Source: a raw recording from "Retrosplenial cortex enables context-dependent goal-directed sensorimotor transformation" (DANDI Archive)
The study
Thirsty head-fixed mice learn to lick for water within 1 s of a 3 ms whisker deflection, but only in one of two background noises, alternating every 20 trials; licking after a tone is always rewarded. The authors ask how context changes cortical activity flow from sensation to movement.

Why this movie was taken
One of many sessions imaging dorsal cortex in calcium-indicator or control mice; not chosen for content, possibly uneventful. Awake mouse RD043, left cortex through the skull, GCaMP6f in layer 2/3 excitatory neurons (line inferred): brighter means more population calcium, though blood volume also alters brightness. Single panel, dF/F minus each pixel's 25th percentile in the clip, -1.7% (black) to +3.8% (white); no haemodynamic, motion or bleaching correction applied here. Anterior right, lateral up, midline at bottom; top right corner is outside the brain. 200 frames, 0.15 s each (15 averaged), 0-29.85 s; pixels 27.8 µm. Events: 2.9 s whisker deflection in brown noise (rewarded), first lick ~3.2 s, water; 14.8 s no-stimulus trial in pink noise (whisker not rewarded) and 22.2 s no-stimulus trial, neither with a lick response. Other movements unlisted. Approximate atlas positions (x from left, y from top, %): whisker S1 (36,42), whisker S2 (34,26), tongue/jaw M1 (74,52), whisker M1/M2 (70,81), retrosplenial (43,90).

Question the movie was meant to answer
Does cortical brightness change around the whisker deflection, licking and no-stimulus trials, and if so where and when?

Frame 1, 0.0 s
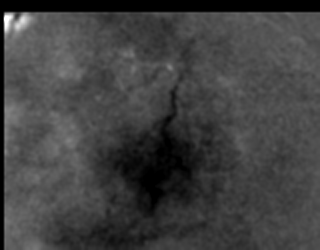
The system is the dorsal cortex of an awake, thirsty mouse, whose layer 2/3 excitatory neurons carry GCaMP6f and fluoresce more when population calcium rises with firing. In the known circuit, a whisker deflection travels through brainstem and thalamus to whisker S1, which passes it on to whisker S2 and whisker M1/M2. Tongue/jaw M1 helps drive licking. The experiment asks how background noise, which tells the mouse whether a whisker touch earns water, changes that route from sensation to movement. The first deflection comes at 2.9 s in the rewarded context.

For now the mouse is between stimuli, and most of the cortex, including whisker S1, S2 and tongue/jaw M1, sits near its own low reference level, with no focal activation. The exception is a strong signal deficit between whisker S1 and whisker M1/M2, probably limb and trunk sensorimotor cortex, with a weaker one along retrosplenial cortex. A branching vessel runs dark into the central deficit, so extra blood absorbing light is a likely contributor, perhaps a delayed vascular response to movement before the clip. Reduced neuronal calcium could add to it; one frame without haemodynamic correction cannot separate the two.

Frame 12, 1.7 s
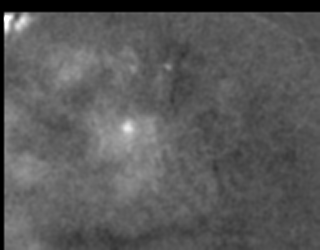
Whisker S1 becomes active without an experimenter's stimulus: between 1.4 and 1.7 s a compact focus brightens sharply near its medial edge, within a weaker halo spreading medially toward the presumed limb and trunk cortex. A rise this fast and local fits a burst of layer 2/3 firing better than a blood-volume change. The deflection is still over a second away, so the drive is probably a self-generated whisker movement or contact, or spontaneous cortical activity. Fainter patches near the same site at 0.3 and 1.1 s suggest a fluctuating background. Tongue/jaw M1 and whisker M1/M2 show no matching focus, so this burst does not visibly recruit frontal motor cortex.

Meanwhile the central deficit mostly clears over about a second, and the dark vessel entering it fades in parallel. That supports a blood-volume contribution to the deficit, though recovering neuronal calcium could also contribute. The retrosplenial deficit clears more slowly, and is nearly gone by 1.7 s.

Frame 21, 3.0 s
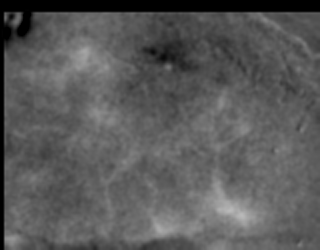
Whisker S1 and S2 respond within about 0.1-0.25 s of the deflection, before the first lick. Compact foci appear at the posterior edge of whisker S1 and in whisker S2, each rising about 1.3% in one 0.15 s step. This fits the known route: in an earlier whisker task, deflection first excited whisker S1 and S2, and mice carrying a calcium-insensitive protein showed no such response (PMC8285666). A GFP mouse in this dataset also shows no rise there after the same stimulus.

Whisker M1/M2 becomes brighter still, with a patch near the midline at the retrosplenial border. Early frontal drive or preparation to lick could contribute. However, vessels and the brain margin are suddenly outlined, so the brain has shifted, and the GFP mouse also brightens along the midline and frontal edge as it licks. The frontal gain is therefore uncertain. Tongue/jaw M1 shows only weak, streaky brightening.

Earlier, the spontaneous S1 burst spread medially into presumed limb and trunk cortex by 1.8 s, with a second focus posterior to whisker S2, then faded over the next 0.3-0.6 s. A shallow central deficit followed until 2.7 s, probably delayed blood inflow, possibly with reduced firing.

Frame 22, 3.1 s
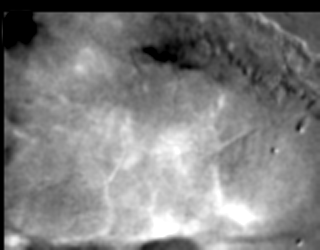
Around the first lick (~3.2 s), activity spreads from a few foci to much of the dorsal cortex within one 0.15 s step. The largest rise is in presumed limb and trunk cortex, about 2.5%, where patchy tissue brightens well beyond the vessels. Whisker S1 also keeps building: its posterior focus reaches about 2.5%, while whisker S2 gains little more. Whisker M1/M2 and the patch at the retrosplenial border intensify to the display limit, and tongue/jaw M1 shows a diffuse gain with no distinct focus.

So broad a recruitment probably reflects whisking, postural movement and lick preparation added to the touch signal; arousal could also contribute. In other mice trained to lick after whisker touch, activity likewise spread from whisker S1 and S2 to frontal motor and limb/trunk areas, and much of it followed anticipatory movements (PMC8285666). Brain displacement has grown, with sharper vessel outlines. The gain along the midline, and the deeper dark band anterior to whisker S2, may be largely motion, since a licking GFP mouse brightens along the midline and darkens at its lateral margin. The limb cortex rise is more than twice the fastest step in that mouse, so calcium probably dominates there.

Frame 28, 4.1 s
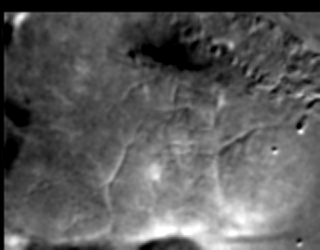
Around the first lick and water delivery, activity concentrates in presumed limb and trunk sensorimotor cortex. The focus there expands to the display limit by 3.3-3.5 s, then contracts, while its posteromedial part goes on rising until 3.8 s and remains as a compact focus. That remnant is fading by 4.1 s. In mouse somatotopy such a shift could mean forelimb cortex giving way to hindlimb or trunk cortex, so limb and postural movement accompanying the lick is a likely drive, though no movement record confirms it.

Whisker M1/M2 weakens and becomes more diffuse but stays elevated, as does the strip beside the midline. Whisker S1 declines from 3.3 s, back to reference by about 4 s, as expected after a brief touch signal. Falling firing and GCaMP6f's sub-second decay could explain the decline, with blood inflow deepening it. Tongue/jaw M1 carries a diffuse gain, strongest at 3.3-3.5 s, but no distinct focus despite licking. Vessel edges remain displaced, so motion still contaminates the weaker regional differences, but not plausibly the large central rise and fall, which a licking GFP mouse does not reproduce.

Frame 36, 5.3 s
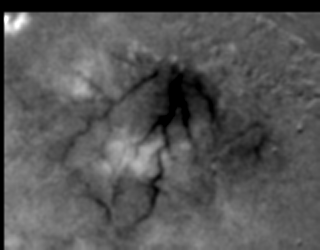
Limb and trunk sensorimotor cortex fires a second, separate burst after the first lick. Its focus reappears by 4.7 s, peaks at 4.8 s and dims by 5.3 s as its brightest part shifts posteriorly, close to the medial edge of whisker S1. Continued licking or postural movement probably drives it. A smaller focus posterior to whisker S2, present from 4.5 s, outlasts the peak.

Whisker M1/M2 and the midline strip fall mainly between 4.5 and 4.8 s, as the displacement edges vanish and the brain apparently resettles. Their earlier prolonged elevation was therefore probably exaggerated by motion.

Meanwhile a branching vessel tree darkens progressively from 4.5 s and now reaches around the central focus. This fits delayed surface-vessel dilation feeding recently active cortex, about 1-2 s after the main activation, with extra blood absorbing light. The spreading deficit in and near tongue/jaw M1 follows the same time course, so it need not mean reduced firing, and could mask calcium there.

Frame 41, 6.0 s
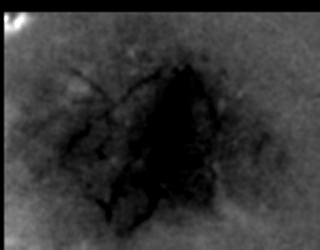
Limb and trunk sensorimotor cortex ends its second burst, and a deep signal deficit takes over its territory. The focus dims steadily from 5.3 s. By 5.7 s only small remnants persist medial to whisker S1, and these have nearly vanished by 6.0 s, as expected when firing stops and GCaMP6f calcium signal decays.

The deficit grows outward from the dark vessel tree. The branches broaden first, then the tissue between them darkens, and by 6.0 s they merge into one central region at the display floor. This order fits neurovascular coupling, with dilation raising blood volume in surface vessels and then probably in the tissue bed. Fading calcium no longer offsets the absorption, and reduced firing may add to it. The deficit returns to much the same place as at 0 s, supporting a similar after-movement origin there.

The focus posterior to whisker S2 stays distinct until about 5.7 s, then fades, so its activity outlasts the central burst. Whisker S1 and tongue/jaw M1 lie within weaker surrounding darkening, so calcium there remains hard to judge.

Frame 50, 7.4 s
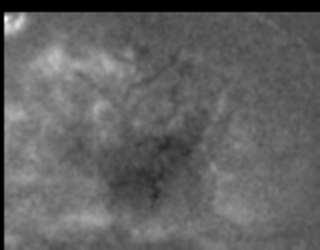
Dorsal cortex recovers from the post-lick deficit, and renewed activity appears posterolaterally. In limb and trunk cortex the tissue deficit shrinks from its lateral and anterior margins toward the posteromedial side, leaving the thinning vessel tree exposed until about 6.9 s and only a shallow remnant by 7.4 s. This gradual clearing, over more than a second and with vessels fading alongside, fits dilated vessels returning toward baseline, though recovering calcium could help. A diffuse deficit posteromedial to whisker S1 deepens until about 6.5 s, then clears quickly, so blood volume probably peaks later there.

Cortex posterior to whisker S2 brightens abruptly between 6.6 and 6.9 s, where some of the earlier focus had lingered. By 7.4 s the activity extends anteriorly to whisker S2, and a small focus stands at the posterior edge of whisker S1. This speed and locality favour firing, perhaps self-generated whisker movement or spontaneous activity, with vascular recovery adding gain. Whisker M1/M2 gains only faintly, and tongue/jaw M1 shows no focus.

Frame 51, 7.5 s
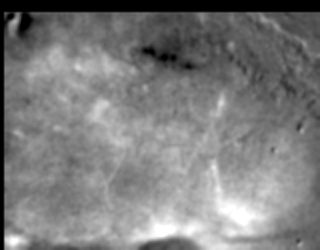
Dorsal cortex activates broadly within one 0.15 s step, although no stimulus is listed here. Limb and trunk cortex rises by about 2%, from a slight deficit to a clear gain, in the same step as whisker M1/M2 and a strip beside the midline brighten to the display limit. Neither therefore leads; frontal cortex only looks brighter because limb cortex starts from the deficit. The pattern closely resembles the one at 3.0-3.1 s, including the dark band anterior to whisker S2 and the suddenly outlined brain margin. A self-initiated movement, such as whisking, licking or a postural shift, is the likely common element.

The limb rise is too fast for blood clearance and about twice the fastest step there in a GFP mouse, so calcium probably contributes most. The midline gain stays within what that mouse shows when it moves, so motion can explain much of it. The recurrence without a deflection means the frontal and limb parts of the 3.0-3.1 s pattern need not be driven by touch. The focus at the posterior edge of whisker S1 grows and extends medially, while activity near whisker S2 persists with little gain. Tongue/jaw M1 shows no distinct focus, only linear vessel edges nearby.

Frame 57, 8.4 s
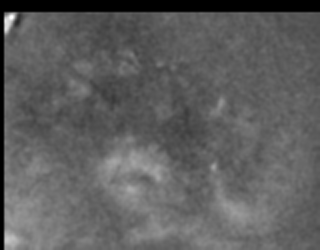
Limb and trunk sensorimotor cortex carries the burst onward as the presumed movement unfolds. It peaks near 7.8 s, then its brightest part moves posteromedially, peaking around 8.1 s before shrinking by 8.4 s. The same shift, with a similar lag of about 0.3 s, followed the first lick. Its return without a listed deflection or water favours a recurring movement pattern, perhaps forelimb giving way to hindlimb or trunk representation. Most displacement edges are gone by 7.8 s, so motion hardly explains this later shift.

Whisker M1/M2 and the midline strip collapse between 7.5 and 7.8 s, together with those edges and while limb cortex is still rising, so motion had again inflated their gain. Two compact foci posterior to whisker S2 stand out at 8.1-8.2 s, then fade.

A dark crescent now cuts into the central focus, perhaps a dilating vessel. A deficit anterior to whisker S2 appears by 8.0 s and spreads toward whisker S1 and the limb cortex border; incoming blood is likely, but reduced firing remains possible.

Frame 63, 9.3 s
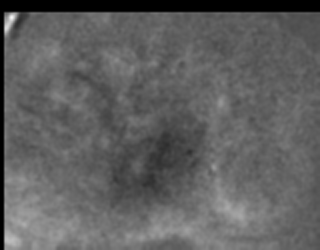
Limb and trunk sensorimotor cortex ends its burst and passes into another signal deficit. Most of the focus vanishes between 8.4 and 8.6 s, so abruptly that incoming blood probably adds to GCaMP6f decay after firing stops. The deficit spreads from the anterolateral border of limb cortex into the former focus and whisker S1, deepening until about 8.9 s. The crescent inside the focus darkens and lines up with a branching vessel, while two more vessels emerge near whisker S2, supporting dilation about 0.8 s after the burst peaked.

This deficit is shallower and shorter than the post-lick one, as a smaller or briefer activation might produce. Whisker S1 and the cortex toward S2 recover mainly between 8.9 and 9.2 s, leaving a fading central core. That lateral recovery is quick for blood clearance alone, so renewed calcium probably helps; whisker S2 brightens modestly around 9.2 s. Whisker M1/M2 keeps a weak, steady elevation, and tongue/jaw M1 shows no focus.

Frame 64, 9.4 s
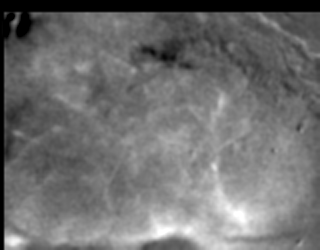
Limb and trunk cortex flips from deficit to activation within one 0.15 s step, again without a listed stimulus, about 1.9 s after the previous such event. Its rise, about 1.7%, matches or exceeds that of whisker M1/M2, which jumps to the display limit together with the midline strip because it starts higher. The dark band anterior to whisker S2 and the outlined brain margin return with them, so another self-initiated movement, perhaps whisking, licking or a postural shift, has probably begun.

Frontal recruitment is plausible because whisker M1/M2 was already weakly elevated. However, its gain continues laterally as a thin, branching, vessel-like line, and the midline gain hugs a dark structure, so displaced edges may supply much of both. This also makes the 3.0 s ranking of whisker M1/M2 above S1 and S2 less secure. The limb rise is too fast for blood clearance alone and faster than any there in a GFP mouse, so a new burst is probably beginning, although its gain is still diffuse. Whisker S1 and tongue/jaw M1 show no distinct focus.

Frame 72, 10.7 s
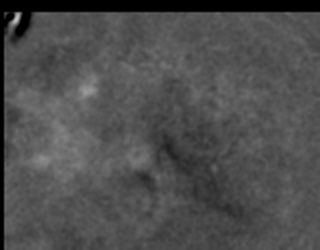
Limb and trunk sensorimotor cortex fires another burst and repeats its posteromedial shift for a third time. Its broad gain at 9.6 s condenses by 9.9 s, and the posteromedial part, beside a dark vessel, peaks around 10.1 s, about 0.3 s after the rest. An anterior lobe, perhaps forelimb cortex, persists to 10.2 s. This recurrence without listed stimuli strengthens the case for a repeated self-generated movement.

Whisker M1/M2 and the midline strip have lost most of their gain by 9.9 s, again well before limb cortex. Margin edges return at 10.1 s without it, so displacement does not always mimic frontal activation, though its direction may differ.

A focus posterior to whisker S1 and S2 strengthens through 10.2 s and outlasts the central burst. Posterior cortex brightens diffusely at 10.5 s, then fades. Meanwhile vessel-like darkening begins near whisker M1/M2 and by 10.7 s reaches limb cortex, probably inflowing blood plus fading calcium. Tongue/jaw M1 shows no focus.

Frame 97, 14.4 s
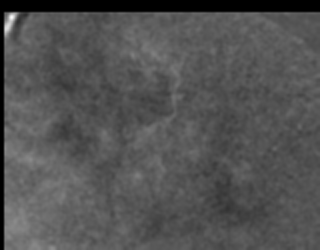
Dorsal cortex passes through another broad post-burst deficit, then a quieter sequence of activity. By 11.3 s, about 1.2 s after the burst peaked, darkening covers limb and trunk cortex, whisker S1 and posterior cortex, an area about as large as after the lick but reaching farther posteriorly. That delay suits blood inflow, perhaps accumulated over repeated bursts, plus falling calcium. It clears first anterolaterally, last in posterior and medial cortex.

Tongue/jaw M1 lies within or at the margin of an elevated frontal band at 11.8-12.6 s, its first clear gain without signs of displacement. Orofacial movement or spontaneous firing could drive it, though blood clearance may contribute. By 13.2 s that gain has faded, and whisker S1 and limb cortex brighten together. By 13.8 s activity is confined mainly to a patch posteromedial to S1 and a small limb-trunk focus, and posterior cortex flares at 14.0-14.3 s. This could be a slow front-to-back progression or separate events.

By 14.4 s most activity has faded. A thin bright branch anterior to S1 suggests a vessel narrowed below its reference calibre, or slight displacement. Cortex thus nears the 14.8 s no-stimulus trial without strong focal firing.

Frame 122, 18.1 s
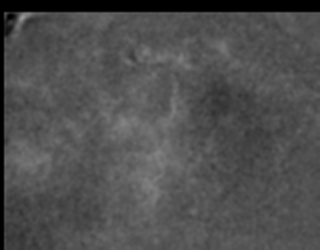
Limb and trunk cortex is already bursting when the 14.8 s no-stimulus trial begins. The medial edge of whisker S1 lights up at 14.6 s, and limb cortex peaks at about 2.5% by 14.7-14.9 s, strongest posteromedially. A smaller focus posteromedial to whisker S1 joins it. Both fade by 15.2 s. The onset precedes the trial, so the trial cannot have evoked it; a flip at the posterolateral margin at 14.7 s hints at a self-generated movement. Whisker M1/M2 stays quiet, and no new activation follows promptly.

A diffuse deficit covers whisker S1 and posterolateral cortex by 15.3-15.6 s and largely clears by 16.2 s. It follows the burst by 0.6-0.9 s, a delay that suits blood inflow, but it is not centred on the burst and no dark vessel tree appears, so a lull in firing is equally possible.

By 16.2 s an elongated focus at the medial edge of whisker S1 and a smaller one in whisker S2 are active together, perhaps a rebound or self-generated whisker input through their known connections. The S1 focus continues a bright vessel branch, but its strength favours calcium.

Activity becomes broader and weaker by 17.0 s. A modest gain near tongue/jaw M1 at 17.6 s gives way to a deficit nearby and laterally by 18.1 s, from reduced calcium or blood inflow.

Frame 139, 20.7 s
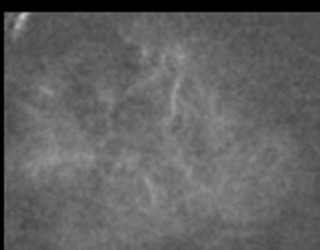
Dorsal cortex runs through three local activity episodes with no listed event. By 18.6 s, three compact foci are active together: one posterior to whisker S2, probably near auditory cortex, and two posterior to whisker S1, probably in visual areas. By 19.1 s the latter pair has vanished into a broad posterior deficit, while the lateral focus lingers faintly. So fast a fall suggests a lull in firing, though blood may add to it.

The medial edge of whisker S1 then activates at 19.5 s and strengthens by 19.8 s toward limb cortex. Compact patches near whisker M1/M2 have joined it by then, without the displaced edges that inflated earlier frontal gains. This S1-first order fits known S1-to-frontal connections and perhaps whisking, but a shared drive is possible.

These foci fade by 20.3 s as posterior cortex reactivates. By 20.7 s only a weak posterior band and diffuse medial and frontal elevation remain. No deep deficit has followed, perhaps because the activation was brief.

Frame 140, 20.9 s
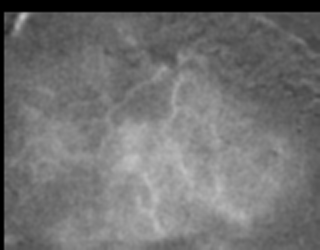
Much of dorsal cortex brightens together within one 0.15 s step, with no listed stimulus and over a second before the 22.2 s no-stimulus trial. The gain spans limb and trunk cortex, the medial border of whisker S1 and the territory around whisker M1/M2. It also fills tissue between vessels, so calcium probably contributes, perhaps from a movement or arousal-linked burst. Two patches medial and posteromedial to whisker S1 are the most focal and fit local firing best.

The outlined brain margin and the dark band anterior to whisker S2 return, as at 3.0, 7.5 and 9.4 s, which suggests another self-generated movement shifting the brain. The rise is about 1% in limb cortex, the medial edge of whisker S1 and whisker M1/M2 alike, roughly half the earlier limb rises and no larger than the fastest steps in a GFP mouse. Motion could therefore account for more of it than before. Vessel branches brighten more sharply, probably from displacement, perhaps with low blood volume. Whisker S1's core and tongue/jaw M1 show no distinct focus.

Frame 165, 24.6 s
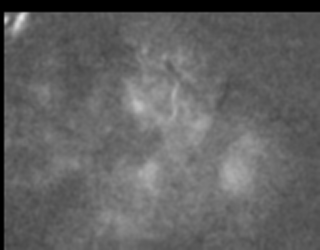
Dorsal cortex shifts from the widespread 20.9 s event to a series of local episodes. Limb and trunk cortex holds its gain at 21.0 s, after the outlined margin has gone, whereas whisker M1/M2 drops at once. Calcium probably sustained the former, while motion exaggerated the latter. Posterolateral cortex then falls into a shallow deficit, from reduced firing, blood inflow or both.

By 22.1 s, just before the trial, activity stretches from anterior to whisker S1 through limb cortex toward whisker M1/M2. Between 22.2 and 22.4 s, just after trial onset, a compact focus jumps by nearly 2% at the anterior edge of whisker S1, with a weaker frontal patch near whisker M1/M2, and fades over about 0.6 s. No stimulus was delivered, and similar foci arose spontaneously, so a self-generated movement or chance timing is likelier than a response. A posterior focus, probably visual cortex, follows at 22.8 s.

Tongue/jaw M1 forms a compact focus near 23.0 s, loses it by 23.6 s and regains it at 24.0 s. By 24.6 s the strongest frontal activity lies between tongue/jaw and whisker motor areas, with anterior whisker S1 and limb cortex active too. Without displaced edges, this favours calcium, perhaps orofacial movement or spontaneous firing. Two oblique dark vessels suggest renewed dilation nearby.

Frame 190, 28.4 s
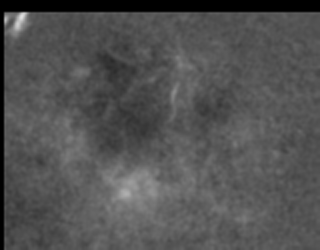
Limb and trunk sensorimotor cortex fires two separate bursts, more than 3 s after the no-stimulus trial and with no listed drive. The frontal focus and the one in anterior whisker S1 have vanished by 25.2 s, while a diffuse gain in limb cortex grows into a broad arc that peaks above 2% at 26.0 s. It decays to about 0.5% by 26.9 s. A second burst then peaks at 27.3-27.5 s, with its strongest part posteromedial, leaving at 28.4 s a compact focus probably in trunk or parietal cortex. Cortex posterior to whisker S1 and S2 joins both bursts. Margin edges return at 27.3 s, so a self-generated movement probably accompanies the second, yet whisker M1/M2 barely gains: limb bursts do not need visible frontal recruitment.

Whisker S1 and the cortex toward S2 fall into a deficit between 27.8 and 28.4 s, 0.6-0.9 s after the second peak, as a shallower one did at 26.9 s after the first. That lag suits blood inflow; in other mice, arterioles of limb cortex dilate about 0.6 s after movement starts (PMC7556878). Fine vessels stay brighter than the tissue, unlike after the lick, but a GFP mouse shows such vessel-sparing dips too, so tissue blood and a lull in firing cannot be separated. Tongue/jaw M1 shows no focus.

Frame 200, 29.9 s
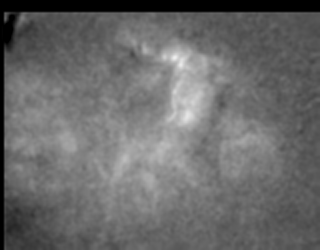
Tongue/jaw M1 now develops its clearest focus of the clip, with no listed stimulus, and probable orofacial S1 rises with it rather than after it. Both climb from about 28.6 s and peak at 29.1-29.3 s, sensory cortex as a diffuse gain and M1 as a compact focus. The M1 focus then fades to a diffuse gain. A self-generated mouth movement with its touch feedback could drive the pair together, but no lick is recorded here. Meanwhile the trunk focus vanishes, the deficit over whisker S1 clears and limb cortex brightens broadly.

In the last 0.15 s step, cortex anterior to whisker S1 and S2, including tongue/jaw S1, brightens abruptly. The largest gain lies near the site of the dark band of earlier movements, and a bright-to-dark reversal at the far posterolateral corner suggests displacement, so motion may inflate it. A renewed orofacial burst remains possible, but it rests on one frame.

Across the clip, the strongest activity follows the rewarded deflection and licking, but comparable spontaneous bursts prevent attributing it to touch alone. Of the no-stimulus trials, the first fell on a burst already under way, and the second preceded a brief focus at the anterior edge of whisker S1; neither shows a clear response.

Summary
In this cortex, layer 2/3 neurons raise GCaMP6f signal when they fire, and blood inflow later absorbs light. Known circuits carry whisker touch from S1 and S2 to frontal cortex, while tongue/jaw M1 helps drive licking. The movie began with a central deficit and a spontaneous burst at whisker S1's medial edge (1.4-1.8 s). After the rewarded deflection, foci appeared in whisker S1 and S2 by 3.0 s, while whisker M1/M2 and a midline strip brightened, partly through brain motion. Limb and trunk cortex rose steeply at 3.1 s, peaked at 3.3-3.6 s around the first lick, and again at 4.8 s. Dark vessels spread from about 4.5 s, merging into a deep deficit by 6.0 s that had mostly cleared by 7.4 s. Similar sequences recurred without listed events from 7.5 and 9.4 s, probably with self-generated movement. Weaker limb bursts followed at 14.7, 26.0 and 27.4 s, with scattered local foci and a motion-affected gain at 20.9 s. Tongue/jaw M1 and probable orofacial S1 rose together at 28.6-29.3 s.

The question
Partly. After the whisker deflection, whisker S1 and S2 rose about 1.3% by 3.0 s and S1 peaked at 3.1 s; a GFP mouse showed no such rise, so this is probably the touch signal. Limb and trunk cortex followed (3.1-3.6 and 4.8 s), too fast for the GFP mouse to match. The midline gain, and part of that in whisker M1/M2, may be motion. Tongue/jaw M1 gained diffusely, without a focus, during licking. A deep deficit followed (5.3-6.6 s), probably largely blood. However, similar limb bursts at 7.5-8.1 and 9.4-10.1 s had no listed event, so touch, licking and other movement cannot be separated there. The 14.8 s no-stimulus trial fell on a limb burst that began at 14.6 s. After the 22.2 s trial, a focus flashed at whisker S1's anterior edge at 22.4 s, but similar foci arose spontaneously. One whisker trial in one context cannot test context.

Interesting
1. Limb and trunk cortex burst repeatedly, each time with the peak shifting posteromedially about 0.3 s later (3.3-3.8, 7.8-8.1, 9.8-10.1 s). A stereotyped movement could recruit body maps in order. I am fairly confident of the shift. Frontal cortex did not clearly lead, since limb cortex rose in the same 0.15 s steps at 7.5 and 9.4 s. Test with body video, motion correction and faster frames.

2. The cortex showed two kinds of deficit. One darkened along vessels before filling the tissue (4.5-6.0 s); others were diffuse, without surface-vessel darkening, and followed limb bursts by 0.6-0.9 s (15.5, 26.9, 28.2 s). Blood probably explains most of the first. The second could be tissue blood or a firing lull; a GFP mouse also shows diffuse, vessel-sparing dips, so a lull is unproven. Test with reflectance imaging and electrical recordings.

3. Tongue/jaw M1 lacked a focus at the lick, yet formed one near 23.0, 24.0 and 29.1 s with no lick listed, the last together with probable orofacial S1. Small mouth movements that do not touch the spout might explain this; at the lick, blood, motion or a spread-out response could hide a focus. Confidence is low. Test with jaw video, haemodynamic correction and functional mapping.

